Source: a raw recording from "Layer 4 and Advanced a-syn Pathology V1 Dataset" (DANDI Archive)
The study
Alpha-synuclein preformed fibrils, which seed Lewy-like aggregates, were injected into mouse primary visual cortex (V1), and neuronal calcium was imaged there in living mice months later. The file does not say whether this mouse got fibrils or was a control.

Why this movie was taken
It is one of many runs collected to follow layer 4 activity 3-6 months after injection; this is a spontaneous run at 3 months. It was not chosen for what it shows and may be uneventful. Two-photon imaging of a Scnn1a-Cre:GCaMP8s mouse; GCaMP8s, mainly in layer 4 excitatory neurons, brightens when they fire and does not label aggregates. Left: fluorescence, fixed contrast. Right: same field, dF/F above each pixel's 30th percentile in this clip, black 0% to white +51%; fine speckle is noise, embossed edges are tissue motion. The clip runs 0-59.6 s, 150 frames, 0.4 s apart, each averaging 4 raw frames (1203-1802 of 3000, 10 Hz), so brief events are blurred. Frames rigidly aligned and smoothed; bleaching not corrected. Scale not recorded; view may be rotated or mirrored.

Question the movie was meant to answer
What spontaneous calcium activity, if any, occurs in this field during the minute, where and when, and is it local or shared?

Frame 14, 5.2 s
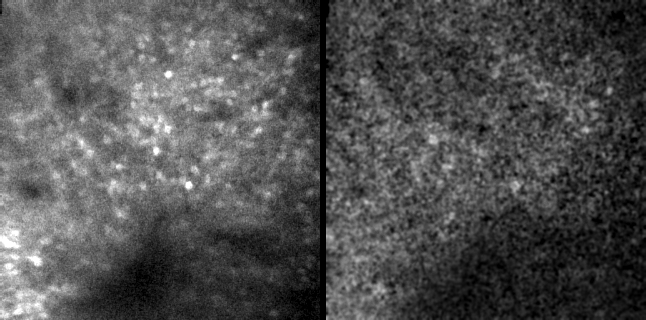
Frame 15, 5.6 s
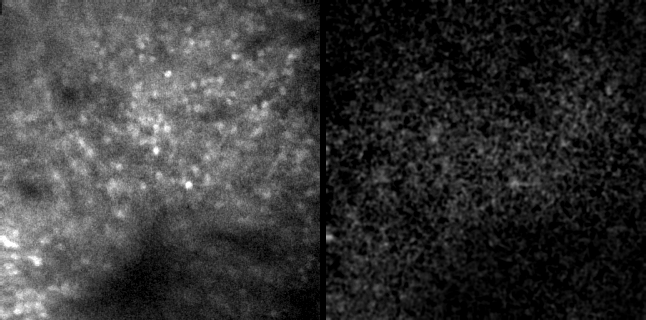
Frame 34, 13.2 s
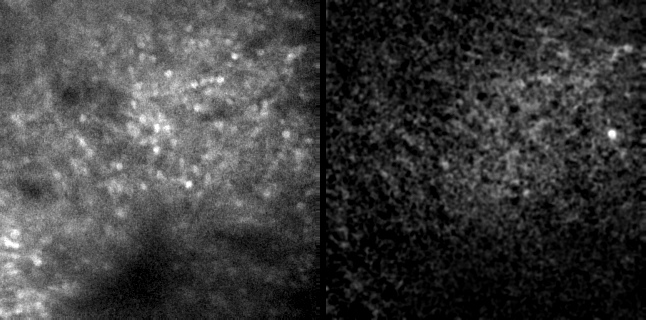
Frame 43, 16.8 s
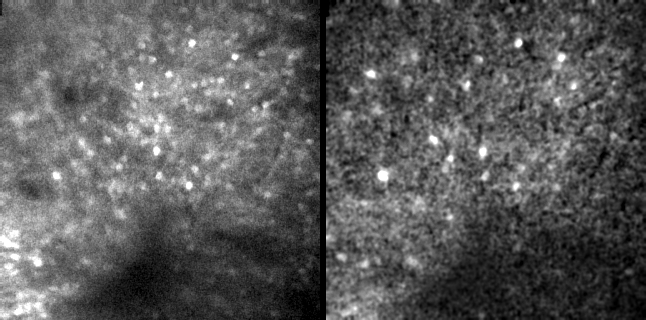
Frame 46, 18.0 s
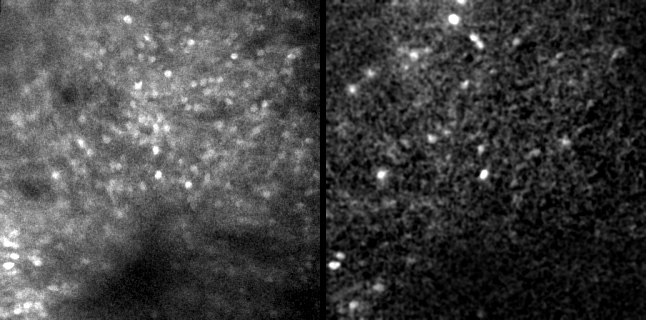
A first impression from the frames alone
Part of the 15-18 s active group seems to reappear at 54.4 s, and two of its members were already paired at 5.2 s. A soma left of centre is raised at 5.2-5.6, 15.2-18.4 and again at 54.4 s. The shadow-side cell accompanies it at 5.2, 16.8 and 54.4 s. At 54.4 s the border soma prominent at 18.0 s also returns, and there is a faint signal at the place of the cell beside the dark patch that was strongest at 16.8 s. Central cells near those lit at 13.6-18 s fire at 50.8 and 56.0 s. The notes treat the spells as different cells taking turns. Reuse of a subset would suggest a recurring ensemble, perhaps through recurrent excitation or common thalamic drive. Three overlaps in one minute may be chance among many cells, and the faint match is weak.

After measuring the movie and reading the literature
Few cells fire again; overlap matches chance
In one minute of spontaneous activity in mouse visual cortex, 8 of 170 active neurons took part in both of two busy spells, no more than the 10 expected by chance, though a small repeating group could have been missed.

A decisive test of a small ensemble is not possible in this clip. With only two spells, planted groups of 4 or 8 cells were never detected, 12 in 3 of 40 trials, and 20 always. What can be asked is whether the spells share more cells than their size predicts. They do not.

I followed each soma with local background removed, because the field brightens and dims by about 10%. The return of individual cells is partly real. The soma left of centre is active at 5.2, 15-18 and 54.4 s, and the border soma at 18.0 and 54.4 s, at the same centroids. The cell beside the dark patch rises for one frame at 54.4 s, above almost all cell-free control regions. The shadow-side cell is paired at 5.2 and 54.4 s, but its place in the 15-18 s group depends on how background is removed, and it fires outside the spells too. The brightest spot left of centre at 54.4 s is another cell, 41 px away, and one of two central cells was quiet earlier.

The first spell recruits 69 of 170 active cells and the second 25; eight are shared, ten expected. This holds across thresholds, background treatments, and when each cell's and each moment's activity is preserved. One cell joins all three spells against 0.6 expected. Response size does not carry over and the order of rising changes.

Some measurements point the other way. Independent time-shifting makes eight look excessive, but ignores that some moments are busy for everyone. Response sizes at 5 s and 15-18 s correlate weakly (rho 0.25). Pair correlations repeat weakly between halves, mostly but not entirely matched by cell-free regions. The largest overlap in the clip is marginal (p 0.04) and lies elsewhere. The shuffle test itself works: groups firing three times were found in 16 of 16 trials, and both grating movies were positive, as was one of four spontaneous movies.

The same-session companion shows a different field. A 5-month grating run includes these cells and shows no consistent pairing, a weak negative.

The cause of the shared spells is untested. Movement or arousal is plausible: fidgets recruit 47% of visual cortical neurons in a survey including layer 4. Recurring spontaneous ensembles are already described in layer 2/3 of mouse visual cortex; nothing new is demonstrated here. No source paper was found and injection status is unknown, so nothing bears on alpha-synuclein. The finding is ordinary: cells recur, but a preferred group is not shown.

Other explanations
1. True small recurring ensemble (recurrent or thalamic). For: A, C, D and A2 all rise by 54.4 s, having been up at 15-18 s; up to about 12 cells would escape the test. Against: no excess overlap, recruitment order not preserved, A without events in the gratings run. About 12%.
2. Neuropil, whole-field brightness or axial motion lifting somata together. For: +/-10% field swings, contrast falling in bright frames, repeatable correlations in cell-free ROIs, B's membership depending on background treatment. Against: A and C are compact and soma-shaped; 0.6% of blank ROIs exceed z 3.5 at 54.4 s against 5.8% of cells. May explain weak matches (B, D, A at 5.2 s), not C. About 14% as the main cause.
3. Mistaken neighbours: true for the brightest left-of-centre spot at 54.4 s and one central cell (50.8 s), false for A and C. About 4% as the whole explanation.

Could processing create it? Averaging 4 frames and smoothing blur onsets to 0.4 s and can merge sequential spikes into apparent co-activity; rigid alignment cannot correct axial motion; the per-pixel 30th percentile leaves field-wide rises in the right panel. They do not create A's or C's localised repeats, but the 60 s excerpt (600 of 3000 raw frames) is what limits the test.

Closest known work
Nearest: PMC8376248 (opened, passages): L2/3 of awake mouse V1, spontaneous and evoked ensembles detected against circular-shift surrogates; about half of ensembles persist over weeks. Same: spontaneous reuse of co-active cells in mouse visual cortex. Differs: L2/3, repeated 5-min sessions, many more frames; here a per-cell shift null is exceeded only because it discards population rate. Left as new: nothing demonstrated; only an untested L4 case.
PMC9512619 (opened, passages): spontaneous fidgets recruit 47% of visual cortical cells across layers, Scnn1a L4 mice included. Same: shared spontaneous bouts including L4. Differs: behaviour filmed, no fibril model, no ensemble-reuse test in the passages read.
PMC8643497 (opened, passages): striatal fibrils raise spontaneous activity and whisking-related pair correlations in S1 L2/3, no correlation change when stationary. Differs: region, layer, known group identity.

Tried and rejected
- Per-cell circular-shift null gave an apparent excess (8 against 2.7); not accepted as evidence of an ensemble because it destroys population rate.
- All-ROI hypergeometric p 0.03 for both 5 s overlaps becomes 0.38 and 0.17 among active cells.
- My first conclusion that B is absent from the 15-18 s group: withdrawn, it depends on background treatment.
- My first statement that only groups of 3-4 cells could be missed: replaced after trace-level planting.
- Split-half correlation structure: mostly reproduced in cell-free ROIs.
- Rigid registration to the 5-month run left errors up to 6 px; replaced by local matching.
- Same-session run as a same-cell test: different field.
- Not run: whole 300 s raw recording, 10 Hz timing, behaviour (not supplied).

